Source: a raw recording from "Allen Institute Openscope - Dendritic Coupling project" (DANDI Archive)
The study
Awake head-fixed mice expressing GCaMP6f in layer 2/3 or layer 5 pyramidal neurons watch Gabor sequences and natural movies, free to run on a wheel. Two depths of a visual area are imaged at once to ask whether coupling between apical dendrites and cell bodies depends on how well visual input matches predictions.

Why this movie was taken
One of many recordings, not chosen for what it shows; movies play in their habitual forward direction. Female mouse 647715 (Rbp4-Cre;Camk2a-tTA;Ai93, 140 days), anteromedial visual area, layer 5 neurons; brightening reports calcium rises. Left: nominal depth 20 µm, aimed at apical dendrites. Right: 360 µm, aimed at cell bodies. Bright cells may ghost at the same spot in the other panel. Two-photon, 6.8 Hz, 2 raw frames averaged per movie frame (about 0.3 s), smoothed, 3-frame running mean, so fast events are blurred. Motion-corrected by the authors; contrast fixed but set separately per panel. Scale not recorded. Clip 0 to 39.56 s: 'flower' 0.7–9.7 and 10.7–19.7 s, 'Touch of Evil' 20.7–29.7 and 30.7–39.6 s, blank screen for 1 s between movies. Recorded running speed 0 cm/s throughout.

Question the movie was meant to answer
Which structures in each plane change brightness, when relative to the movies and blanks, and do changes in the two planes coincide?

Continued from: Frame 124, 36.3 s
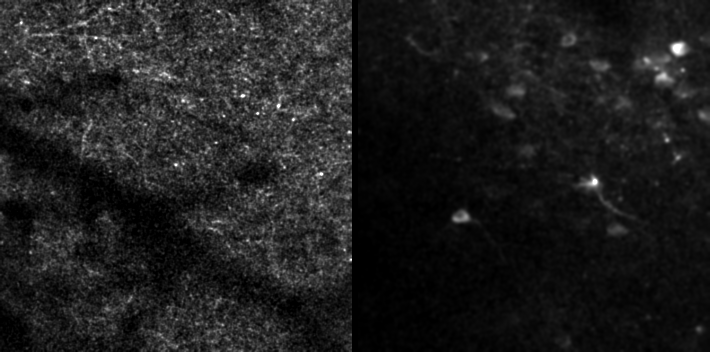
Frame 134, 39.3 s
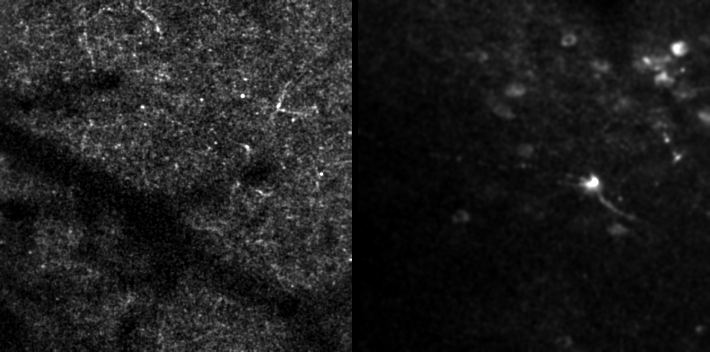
The early burster clears one calcium load and fires again, while the isolated neuron only recovers. The burster's soma dims by 37.2–37.8 s and its long process is nearly lost. Both rebound by 38.4 s, and the soma is brilliant by 39.3 s. The neighbour below stays fairly steady, so refocusing alone cannot explain this. The branched process and punctum fade and return with the cell. The isolated soma holds part of its signal to 37.8 s, then dims as the other rebounds, so their earlier overlap was not lasting synchrony. A small structure beside the saturated cell brightens sharply at 36.9–37.5 s and again near 38.4 s, probably separate spiking.

The new burst starts about 7.1–7.7 s into "Touch of Evil", when this soma was fading in the first showing, so these scenes do not drive it reliably.

In layer 1, the crossing branches disappear by 37.2 s. The edge pair of branches seen at 1.5 and 27 s lights again at 37.8–38.7 s, as the burster rebounds. The forked branch last seen near 20 s emerges by 38.4–38.7 s and is strong by 39.3 s, with another diagonal branch and short segments near the vessel; a bright blob at the soma's own position is probably optical crosstalk. They accompany the burst, perhaps through backpropagation or shared input, but partly different branches appear at each burst and some change in focus is likely, so coupling remains unproven.

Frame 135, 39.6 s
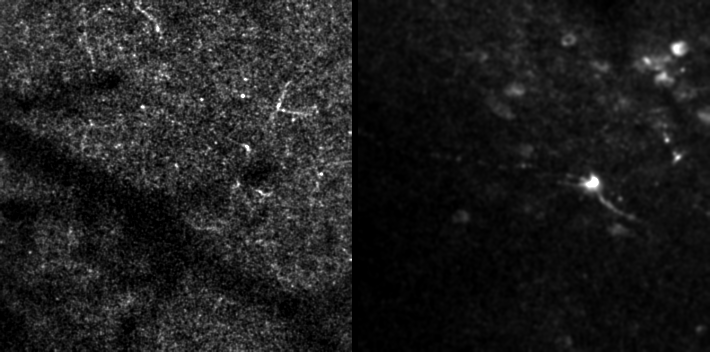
The early burster still holds its calcium load as the recording ends, with no recovery yet. Its soma stays brilliant and its short and long processes stay lit. A faint beaded line on the opposite side of the soma from the long process becomes easier to follow. It may be another of this cell's neurites filling with calcium, though it could be a neighbour's. The branched process and punctum also remain bright.

In layer 1, the forked branch and the short segments near the vessel persist and a few strengthen slightly, while an arc near the upper edge fades. The blob at the burster's own position is probably its crosstalk ghost and does not count as a dendrite. The two depths are therefore active together here, but slight focal change remains possible and no dendrite can be traced to this soma.

Across the clip, bursts came from a few layer 5 cells and mostly failed to recur with the same scenes, which favours variable or internally driven firing; the exception is one neuron's rise at a matching moment of both "Touch of Evil" showings. Tuft events sometimes overlapped bursts and sometimes occurred alone, so this field shows no consistent pairing, but cannot rule out coupling within individual neurons.

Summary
Layer 5 pyramidal neurons have deep somata and apical tufts in layer 1. Spikes admit calcium at the soma and can backpropagate, while tuft input can raise dendritic calcium locally. In this resting mouse, activity was sparse and came mainly from three neurons. A central and an isolated soma were bright at the start and recovering, probably from earlier spiking. A third, the early burster, fired from about 0.9, 3.2, 8.3 and 9.7 s, its neurites brightening with its soma and fading first; it fell quiet by 15.1 s, rose modestly from 26.0 s, and burst again from about 36.0 and 38.4 s. The central soma burst at 20.4–21.6 s. The isolated soma was active at 17.1–18.0, 24.2–25.7 and 36–38 s. Layer 5 was largely quiet at 28–35 s. Layer 1 segments switched on for a second or two, notably at 1.2–2.1, 10–12, 16–17.7, 19.5–20.1, 26.6–27.2, 36.3–36.9 and 37.8–39.6 s. Tissue moving through focus probably affected both planes near 17 and 20.7 s and from 32 to 35 s.

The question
Partly answered. Deep changes were mainly in a few somata and their neurites; superficial changes were in short segments, forked or crossing branches and puncta. Bright somata also left faint crosstalk ghosts in the superficial plane, which do not count as dendrites. Bursts began during movies and around blanks, with no widespread response at movie onsets or offsets. The early flower bursts did not recur at matching times (including 10.9, 14.4 and 18.2–18.6 s), nor did the isolated cell's burst at 33.2–33.8 s. The early burster did rise 5.3–5.6 s into both "Touch of Evil" showings, weakly then strongly, so some visual drive is possible. Activity at the two depths overlapped near 1.5, 16.2, 20.7, 36.3 and 38–39.6 s. A deep burst lacked a clear superficial event at 24.5 s, and a fork was active without a burst at 19.5 s. In primary visual cortex, nearly all tuft events are also seen in the soma, while about 40% of somatic events fade before the tuft (PMC6974354), so superficial events alone may belong to somata outside this plane. Untraced dendrites, blur and focal movement leave coupling unresolved.

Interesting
1. Candidate tufts. A layer 1 segment beside the central soma's position faded with that soma at 0–0.9 s and faintly returned with its burst at 20.7–21.0 s, though it also lit weakly at 25.4–25.7 s without it. A pair of edge branches lit at 1.5, 26.9 and 38.1 s, each time with the early burster raised, but not at its other bursts. The forked branch was active at 19.5–20.1 s, when that soma was dim, and at 39.0–39.6 s. Confidence: low to moderate. Test: trace each cell through a z-stack, then image soma and tuft faster with focus tracking.

2. Neurite before soma. At 2.1 s the long process kept under 10% of its rise and the soma more than half, and later bursts repeated the order. The soma's clipped peak exaggerates the gap. Higher surface-to-volume ratio strongly speeds calcium decay in models of neocortical dendrites (PMC2034355). Confidence: high for the order, moderate for the cause. Test: fit decay constants without clipping and identify the process as axon or dendrite.

3. A persistently bright, filled soma. It was brightest in the first second and then dimmed, so part of its brightness was probably an earlier calcium rise. Nuclear accumulation of the indicator can be harmful (PMC5904127), but in a recording of apparently the same field 11 days later the likely same cell was no brighter than its neighbours and ring-like, which argues against irreversible filling; a different depth could also explain it. Confidence: low. Test: image it unsaturated over days at matched depth, with histology.

